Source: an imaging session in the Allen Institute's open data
# A motor cortex neuron that got brighter and earned less water

For 29 minutes, one excitatory neuron in a mouse's motor cortex controlled a water spout. The cell grew brighter, and the spout reached the mouth on 85 of 96 trials, somewhat faster at the end than at the start. That looks like learning. Yet the cell burst about 13 times a minute from beginning to end, whether or not a burst could do any good, and the mouse's income fell from 3.5 to 2.5 rewards a minute.

The bursts grew taller, and the glow between them rose too. It crept upward until it sat on the task's threshold, which helped the spout along but held up the start of each new trial. Four cells that controlled nothing brightened even more, and slow movement of the brain probably produced part of the change. Meanwhile the mouse seemed to be losing interest in water, and several other cells followed the events of a trial more clearly than the rewarded one did.

## The circuit and the task

Layer 2/3 of motor cortex is a network of pyramidal neurons that excite one another, receive sensory and thalamic input, and help drive the output layers below. A brain-computer interface asks whether the brain can find one of these cells and put it to use, with only reward and feedback as a guide. In the published version of this task, mice did so within minutes (Daie and colleagues, 2026, bioRxiv preprint). By trial 40 the rewarded cell's activity had grown 2.2-fold, while most surrounding cells changed little.

This mouse was a head-fixed female, nearly seven months old, whose excitatory neurons made the calcium indicator GCaMP6m. A two-photon microscope followed 22 hand-picked cells about 125 micrometres deep in the left primary motor cortex, roughly ten times a second. The cells were watched for 2.7 minutes before the task and then throughout it. One was the conditioned neuron, the cell wired to the spout. The others are called neighbours here because they shared its field of view, about 0.7 millimetres across.

Each trial began with the spout pulling away and a tone sounding. The further the conditioned neuron's fluorescence rose above a fixed threshold, set near its median before the task, the faster the spout returned. Below threshold it still crept forward, too slowly to succeed. If the spout arrived within ten seconds, a lick released water. One more rule matters a great deal: after a reward, the next trial could not start until the cell had briefly dropped below that same threshold.

The spout followed the cell with a delay of about 0.7 seconds. Below, "early" and "late" mean the first and last 32 trials.

## The cell could already do most of the job

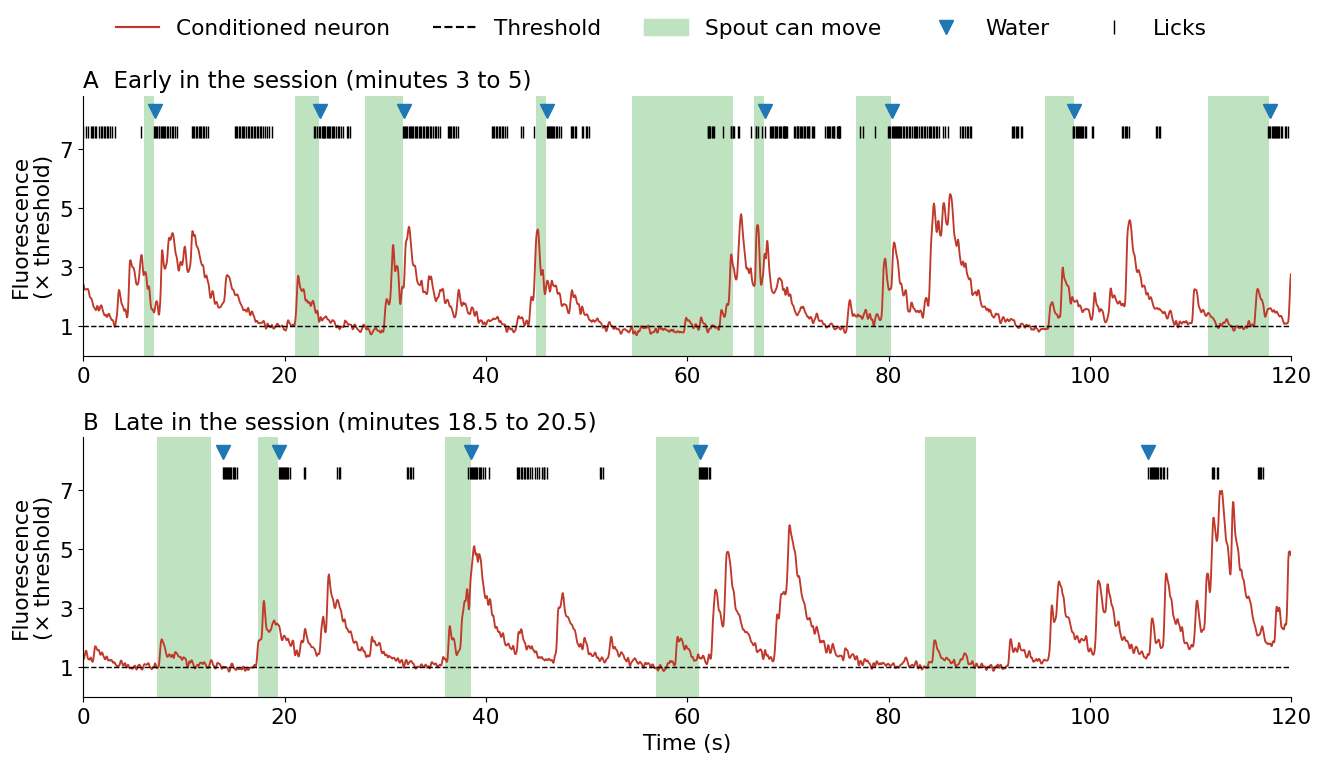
The conditioned neuron fired in bursts, seen as sharp rises in fluorescence that faded with a time constant of about 1.6 seconds. Counting rises of at least 70% of its baseline, it produced 371 during the task. Little was needed to win. Of the 85 successes, 77 followed just one or two bursts, and nine of the 11 misses contained none. The indicator's slow fade turns a brief volley of spikes into seconds of spout movement.

The cell's fluorescence alone reproduces the outcome of 95 of the 96 trials, so one can ask what its activity before the task would have earned. The answer is success on about 80% of trials, against the real 89%. That estimate is loose, between 61% and 95%, because the earlier recording was short. The clearer gain was in speed: a median of 3.7 seconds to bring the spout in, against about 6.4.

That gain came almost at once. The cell burst about 8 times a minute before the task and 13 times a minute during the first ten trials, or 11 and 15 after allowing for its dimmer baseline beforehand. Its rates over the three thirds of the session were then 13.2, 13.6 and 12.3. Across the first 40 trials, where the published mice improved, the spout came no faster.

A single step followed by a plateau is most simply explained by a change of state, as a resting mouse meets sounds, a moving spout and water. Very fast learning cannot be excluded, nor can a strategy carried over from earlier days. With so easy a target, there was little pressure to do more.

## Its bursts largely ignore the trial

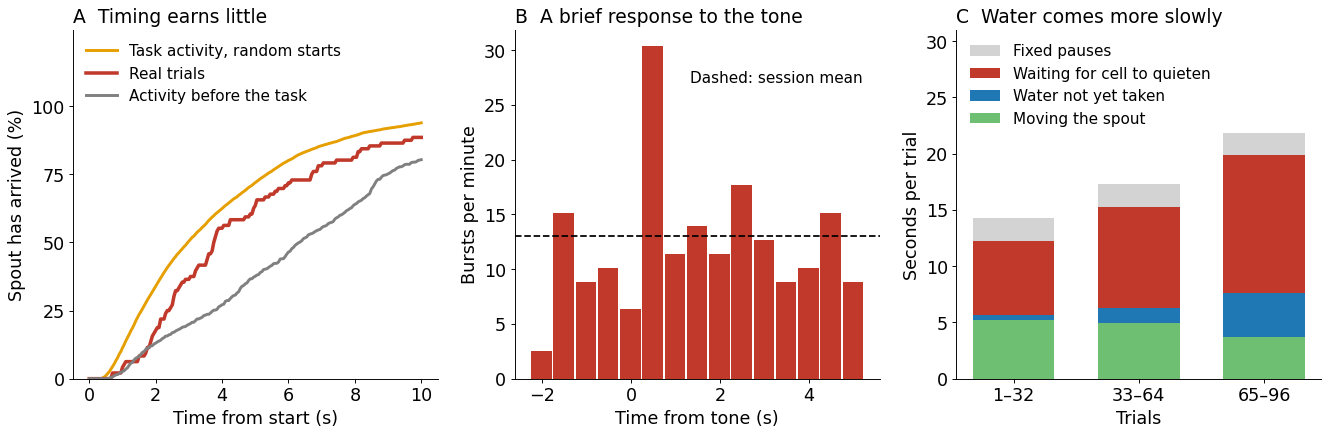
A neuron under skilled control might save its bursts for the moments when they move the spout. This one burst 12.3 times a minute during those moments and 13.3 times a minute outside them. They made up 26% of the session and held 10% of the cell's above-threshold fluorescence. A simulated cell bursting at random gives nearly the same split, 23% and 11%, because the spout arrives soon after activity begins.

Trials started at random moments would have done at least as well as the real ones, with 94% success and a median of 3.0 seconds (panel A). Real trials carry a handicap in this comparison, since most begin just after the cell has gone quiet. The same rule makes the cell's average fluorescence rise after the tone, and a peak before reward is guaranteed because bursts cause rewards. Neither average shows intent.

One piece of timing was real. Between a quarter and three quarters of a second after the tone, the cell burst on 24 of 95 trials (panel B; p < 0.002). About ten would be expected, even after equally quiet spells. With that head start all 24 trials succeeded, in a median of 2.5 seconds against 4.2 for the rest.

The cell therefore receives some input when a trial starts, probably from the sound, the retreating spout or the mouse's reaction to them. Reward might be expected to strengthen such a response, but it showed no steady growth, appearing on 6 early trials, 12 middle trials and 6 late trials. In the published mice, too, activity early in the trial changed little, and the gains came just before reward.

## A rising floor turned help into hindrance

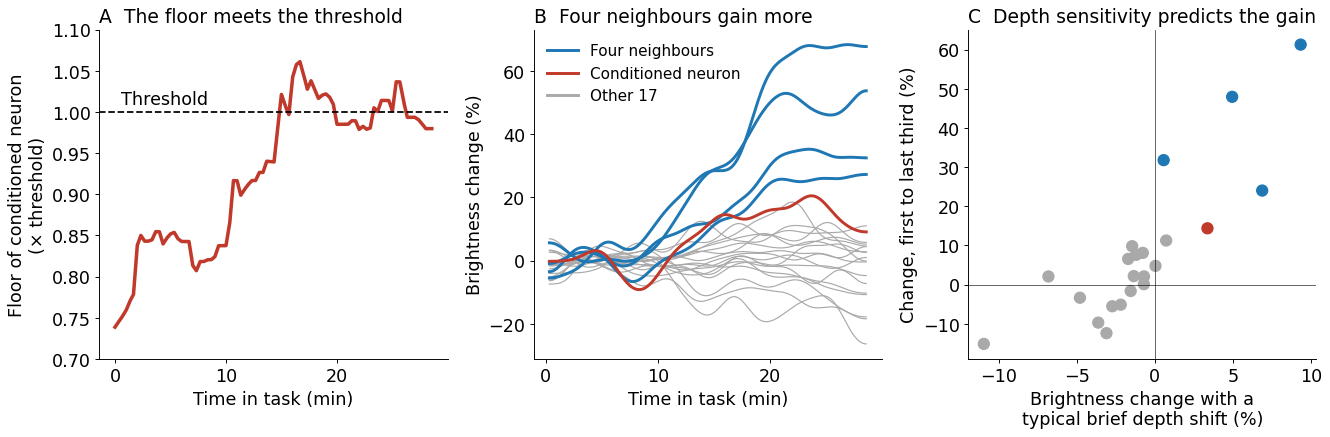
The cell's floor, the level of its dimmest 5% of moments, averaged 83% of the threshold early in the session. It reached the threshold at about 15 minutes and stayed close to it (panel A). The cell spent 45% of the time below threshold before the task, 27% early in the task and only 9% late. Its bursts grew about a quarter taller from early to late, nearly in step with the floor, as if the whole signal had been turned up.

A higher floor pushes the spout along. Mean travel time fell from 5.2 to 3.7 seconds, counting misses as ten, and successes went from 27 to 30 out of 32. Neither trend is statistically secure. With the rise in the floor taken away, late trials would have lasted 4.6 to 5.2 seconds, depending on how it is removed. Most or all of the apparent improvement goes with it.

A higher floor also makes it hard to finish a trial, because each burst must fade almost completely before the next one comes. The mean wait from water until the cell was judged quiet grew from 7.8 to 13.5 seconds; with a steady floor it would have stayed near 7. The typical wait changed little, from a median of 8.2 to 9.4 seconds, but long stalls multiplied. Waits of more than 15 seconds followed 1 of 27 early rewards and 12 of 29 late ones. The longest was 46 seconds.

The whole trial cycle stretched from 14.3 to 21.9 seconds (panel C of the previous figure). The cell saved 1.5 seconds per trial in moving the spout and lost 5.6 in failing to fall below threshold. The mouse lost another 3.5 by being slow to drink. Daie and colleagues saw a mild form of this cost, with pauses lengthening by about a second while reward rate still rose. Here, over a longer stretch of trials, the cost outweighed the benefit.

## Four neighbours brightened more, and focus is a suspect

From early to late, leaving out an unsteady first half-minute, the conditioned neuron's mean fluorescence rose 14%. Four neighbours rose by 24%, 32%, 48% and 61%, mostly between the tenth and twentieth minutes (panel B above). The other 17 changed by a median of 2%, so the field as a whole did not brighten.

It is tempting to see an ensemble being reinforced along with the rewarded cell. But the four hardly fired together. Their second-to-second correlations with the conditioned neuron were 0.01 to 0.16, and with each other no more than 0.18.

Something else predicted which cells would brighten. The brain shifts slightly in depth for seconds at a time, and some cells get brighter with such a shift while others get dimmer. Each cell's sensitivity to these brief shifts predicted its change over the whole session, with a rank correlation of 0.86 (panel C). Sensitivity measured in the early trials alone, before the rise began, did nearly as well at 0.76. Even the flicker that accompanies individual licks, too fast to be a calcium signal, predicted the slow change, with a correlation of about 0.65 at the best-matching moment of the lick.

Part of the mechanism is therefore probably optical. A cell lying at the edge of the focal plane brightens as the tissue carries it further in. The field did move, by about 15 micrometres sideways, which the microscope tracked. Depth movement is known to distort apparent links between activity and behaviour, at least in imaging of synapses (Ryan and colleagues, 2020, Journal of Physiology).

Some results resist this explanation. The estimated drift in depth was only about a micrometre or less, and it accounts for under half of each of these five cells' gains. After allowing for brightness, two of the four neighbours burst 20 to 30% more often late in the session, though the other two did not. Three other cells lost a third to a half of their bursts while their floors held steady. Brief brain shifts also tend to accompany body movements, so cells that prefer stillness could show the same pattern in a mouse that is settling down.

My best guess is a mixture of shifting focus and changing state. Nothing in the pattern singles out the rewarded cell.

## The neuron kept working after the mouse eased off

The mouse's eagerness declined steadily. It licked a median of 31 times per reward early and 14 times late. It licked during the last second of the spout's approach on 67% of early successes and 23% of late ones. On nine trials it left the spout waiting at its mouth for 4 to 37 seconds, and eight of those fell in the second half of the trials. The final reward had waited 18 seconds when the task was stopped. Satiety is the obvious explanation, although fatigue would look similar.

The conditioned neuron took no notice. During 145 seconds in which water was available and the mouse was not taking it, the cell burst 12.4 times a minute, essentially its usual rate. Success held up in the part of the session when the mouse seemed to care least.

If the bursts were an effort to get water, they might have waned with the appetite for it. My guess is that they reflect ongoing input to the cell, perhaps related to posture or small movements, which the spout converted into rewards. They are not simply a by-product of licking, which fell by about two thirds per minute of task.

## The start of a trial brings a flash and then a dip

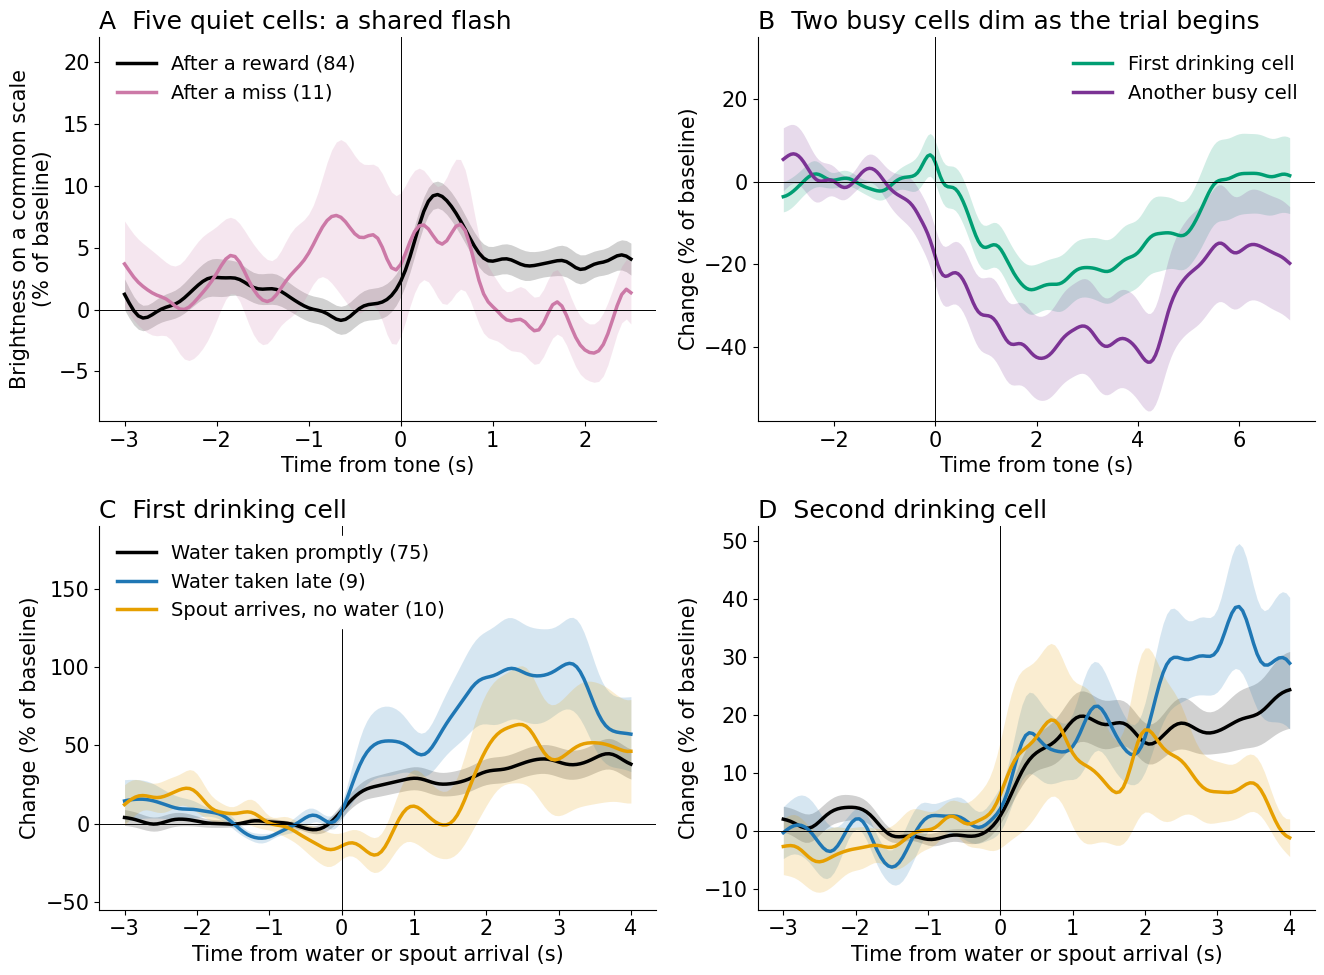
Within about half a second of the tone, 14 of the 22 cells brightened reliably, by 5 to 17% of baseline. That seems to be a broad response, but even nearly silent cells showed it (panel A; shading gives standard errors). In them it peaked at 0.35 seconds and lasted about 0.6 seconds, much briefer than the conditioned neuron's bursts. Once this shared signal was removed, only two of the 14 kept a reliable rise.

The flash probably comes from the neuropil, the mesh of axons and dendrites around the cell bodies. If so, a volley of activity sweeps the layer at trial onset and makes few of these cells fire strongly. It did not adapt over the session: after rewarded trials it measured 8% early and 10% late.

Whether it depends on the previous outcome is unclear. After the 11 misses the tone brought no further rise, but the signal had already climbed in the preceding second and ended at much the same level, 6% against 8% after a reward. The circuit may already be aroused after a miss, or the effective event may be the spout leaving the mouth, which happens only after a success.

A slower and opposite change followed. Five cells dimmed between 1.5 and 3.5 seconds into the trial, and only one neighbour stayed brighter. The two largest dips, 25% and 39% of baseline, belonged to two of the four cells that brightened over the session (panel B). Both survived allowance for neuropil and measured motion. They needed a long pause beforehand, reaching 45% and 66% when the last water was more than 12 seconds past and vanishing when it was less than six.

These may be cells that become active during idle spells and are inhibited, or lose their drive, when the mouse attends to the spout. Daie and colleagues found that cells active before the trial showed the strongest changes in connectivity with learning. The evidence here is modest, however. The two cells' burst counts fell by only about a fifth, which could be chance, and one began to dim before the spout moved. A change in posture could contribute.

## Drinking recruits its own cells

Six neighbours brightened in the seconds after water, by 4 to 38% of baseline, and one dimmed. Two of them, called drinking cells in the figure, clearly fired more. Comparing three seconds before and after all 84 rewards, and counting smaller bursts too, one went from 43 to 82 and the other from 9 to 34 (both p < 0.001). Part of each rise was recovery from a lull during the spout's approach. The conditioned neuron showed only a marginal excess of bursts, in the first half second.

The mouse's late lapses provide a natural experiment, because they separate the spout's arrival from the water. Both drinking cells brightened on all nine occasions when the mouse finally drank after a delay (panels C and D). When the spout arrived and no water followed, they brightened on only five and six of ten occasions. The average responses to arrival were not reliably smaller, so a contribution from the spout itself remains possible.

The two cells differed during 124 bouts of licking without new water. The second gave about half its usual response, while the first gave none. The second may thus follow the tongue and jaw, and the first something closer to receiving or swallowing water. Dry bouts were shorter, however, so the first cell might simply need more licking. Reward responses in mouse motor cortex are known from other work, in pyramidal cells as well as inhibitory ones (Lee and colleagues, 2022, eLife).

The first drinking cell also offers the session's best hint of a changing response. Relative to its own brightness, its rise after water grew from 8% to 28%, and its dip at trial start deepened from 4% to 22%. Longer pauses late in the session explain some of the deeper dip, and among 22 cells one such trend could arise by chance.

## What this session says about the circuit

This patch of layer 2/3 carried signals about when a trial began and when the mouse drank. The conditioned neuron shared in the first, weakly. It therefore had a well-timed input and sat among cells that registered the outcome, which are plausible ingredients for learning. Even so, 84 rewards left its burst rate and its response to the tone about where they stood in the first trials.

This is one mouse, one session and 22 selected cells, with no record of body movement or pupil size, and it does not contradict the learning seen across many animals. My guess is that the cell succeeded too often for reward to distinguish good timing from bad. The step that cost most time was falling below threshold afterwards, and in half an hour the circuit showed no sign of learning that.

